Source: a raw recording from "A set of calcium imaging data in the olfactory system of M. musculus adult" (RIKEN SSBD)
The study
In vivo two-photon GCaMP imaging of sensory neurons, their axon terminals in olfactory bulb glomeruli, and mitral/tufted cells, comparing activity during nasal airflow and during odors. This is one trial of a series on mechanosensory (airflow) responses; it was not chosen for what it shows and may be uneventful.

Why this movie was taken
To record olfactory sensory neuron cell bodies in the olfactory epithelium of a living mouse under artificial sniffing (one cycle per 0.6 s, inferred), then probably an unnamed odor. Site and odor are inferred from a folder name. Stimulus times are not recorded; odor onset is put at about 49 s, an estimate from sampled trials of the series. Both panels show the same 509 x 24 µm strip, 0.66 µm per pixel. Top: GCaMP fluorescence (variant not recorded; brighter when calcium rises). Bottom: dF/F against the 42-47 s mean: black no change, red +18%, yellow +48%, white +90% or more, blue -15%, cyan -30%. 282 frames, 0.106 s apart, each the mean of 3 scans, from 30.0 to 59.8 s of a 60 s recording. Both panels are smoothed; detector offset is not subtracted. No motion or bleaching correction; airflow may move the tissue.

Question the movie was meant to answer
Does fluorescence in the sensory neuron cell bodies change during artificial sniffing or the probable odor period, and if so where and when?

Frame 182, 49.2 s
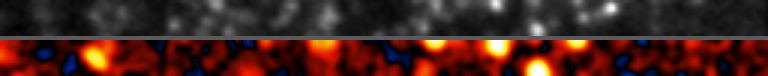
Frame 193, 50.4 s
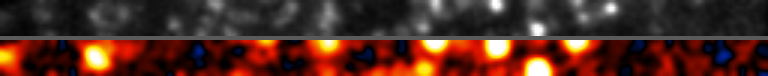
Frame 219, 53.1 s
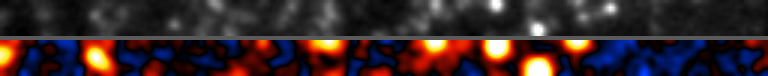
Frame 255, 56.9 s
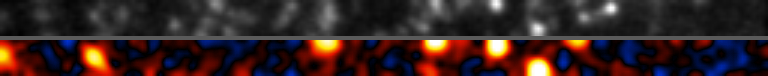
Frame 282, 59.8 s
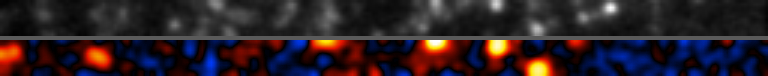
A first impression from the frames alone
Scattered responders start to fall together at about 54-55.5 s, a possible sign of stimulus offset. The sniff pulse can be removed by comparing frames at the same sniff phase. Near the peak phase, the 290 µm soma is at the display ceiling at 50.4 and 54.6 s but only about 50% above baseline at 58.8 s. Near the trough, it is about 85-90% at 53.1 s, about 65% at 55.5 s and about 45% at 58.0 s. The 33 µm and far-end somata also shrink clearly between 54.6 and 55.5 s. Adaptation set separately in each cell would probably bend each trace at its own time. A shared bend about 6 s after onset would fit odor ending, for example a pulse of roughly 5 s, which is a guess. The notes describe unequal decay but no common break. The ceiling and the few sampled frames leave this uncertain.

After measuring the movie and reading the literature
Smell neurons do not start fading together
After a probable odor starts, eight sensory neurons in one patch of a mouse's nose brighten within about half a second of each other but begin to fade at different times, repeatably over four trials, so the movie gives no clear sign that the odor stopped at 54-55.5 s, although a later quickening of the fade in some of these cells is not ruled out.

A sensory neuron in the nose that meets an odor raises its calcium, then loses it because it adapts or because the odor has gone. If many neurons began to fall at one moment, the odor probably ended then. The first reader saw this at about 54-55.5 s.

The deciding test, a valve log or a trial without odor, does not exist here, so the cause of the fall stays untested.

I recovered fluorescence from the gray panel, averaged it over the 0.6 s sniff, and opened three more trials of the same field. For two saturated cells I used unsaturated surrounding pixels. All 8 responders fall late in the movie, while non-responding neurons stay nearly flat.

They do not start together. By 54.2 s, 5 of 8 cells had already lost 15-42% of their peak, among them 2 of the 3 cells named. The third named cell holds a plateau and turns down near 53.7 s. The time to 80% of peak differs by 1.84 s (SD) between cells and 0.49 s within a cell, and the difference survives when only interior cells are compared.

Could processing have made either result? The color scale did help make the first reader's: two of the named cells are near white in 74-84% of frames at 50.4-54.6 s, which hides their early fall. The third is rarely clipped, so its turn is real. Gray and color panels agree wherever unclipped, a different gamma keeps the order of decline, and the measured in-plane shift is too small to matter; axial motion was not tested. Sniff averaging blurs times by about 0.6 s.

Several measurements go against me. On a log scale 5 of 8 cells fall faster after 55 s, significantly in three. Four cells accept one change point near 54 s, and the rejection of one for all eight depends on two cells on the linear scale. Against a general offset, one cell slows in all four trials and two more do not speed up. An odor end at 54-55.5 s is therefore unsupported but not excluded (about 20%). Continuing odor with cell-specific adaptation (about 45%) and an earlier end near 51-52 s, when 5 of 8 cells peak (about 30%), are likelier.

The nearest paper opened, PMC7335155, images single neurons at the same site and says it characterizes their dynamics; decline times were not analyzed in the passages read. The probable source, Iwata and colleagues 2017, could not be read. The claim of a shared start should be dropped, and what is left is modest.

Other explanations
The first three are exclusive causes of the decline; about 5% is left for other causes, including imaging artefacts.
1. Odor goes on, cells adapt at their own rates: about 45%. For: decline begins at cell-specific times; sniff-locked excess in D436 and F328 is steady to 59.8 s (0.044, 0.049, 0.031, 0.037 and 0.060, 0.037, 0.061, 0.063 of the response). Against: the excess is absent or inconsistent in the other cells (E578 positive only after 55 s, H422 negative at the end), and D436 and F328 are top-edge cells where movement may contribute.
2. Odor ends earlier, near 51-52 s, with unequal calcium decay: about 30%. For: 5 of 8 cells (A537, B496, C97, E578, H422) peak at 51.0-52.1 s in all four trials. Against: F328 and G2 peak at 52.2-53.9 s; G2 is late both to rise and to fall, which affinity alone would not predict.
3. Odor ends at about 54-55.5 s on top of decline already under way: about 20%. For: log-rate acceleration in 5 of 8 cells, downturn in G2 and F328. Against: E578 slows in 4 of 4 trials, H422 and D436 do not speed up.
4. Bleaching, drift or in-plane motion: under 3%. Non-responders are flat and measured shift is too small; axial motion untested.
Separate question: did the ceiling and sniff sampling make the impression of a shared start? Likely for C97 and E578 (about 85%); not for G2.

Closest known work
Nearest opened: PMC7335155 (passages): two-photon imaging of single OSN somata in the olfactory epithelium with odor dF/F time courses, and a statement that response dynamics of individual cells were characterized. Same signal and site; differs in freely breathing mice and a focus on mixture antagonism. What is left: the cell-specific decline times of 8 somata under imposed sniffing, not analyzed in the passages read; its full text and figures were not checked for it.
PMC4585128 (opened in passages): a 30 s odor reduces later glomerular responses, attributed to OSN adaptation. Same proposed process; glomeruli and GCaMP2, not somata.
PMC6597857 (opened in passages): artificial inhalation, GCaMP6f in OSN terminals, durations and times to peak. Single inhalations at 0.25 Hz, chosen to limit adaptation.
PMC3240484 (not opened, abstract): receptor neuron bursts have odor- and glomerulus-specific durations and latencies. Same principle.
PMC5696509 (not opened, abstract): Drosophila OSN dynamics depend on the neuron-odor pair.
PMC8369031 (opened): adaptation review; passages returned concern mitral/tufted cells.

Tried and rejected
One change point for all cells: worse than separate ones, but the rejection is fragile. Fitted hinge time as evidence of offset: rejected, as smooth curves give 55.5 s, near mid-window, and windows starting at 53 s move G2 to 57.0 and F328 to 55.8 s. Smooth curve for every cell: rejected for A537 and G2 on the linear scale; quadratic has the lower chi2 in B496, C97, E578, H422 and is near equal in D436, F328. Raw sniff-locked amplitude as proof of odor: much of it is multiplicative flicker also present at baseline and in cell-free areas. After removal, D436 and F328 are positive in all four windows, E578 only in the last two, A537, B496 and C97 negative, G2 near zero, H422 mixed; the negative values in A537 and B496 may come from their annular ROIs. Wrong inverse gamma: exponents 1.0-1.6 keep the order of decline.

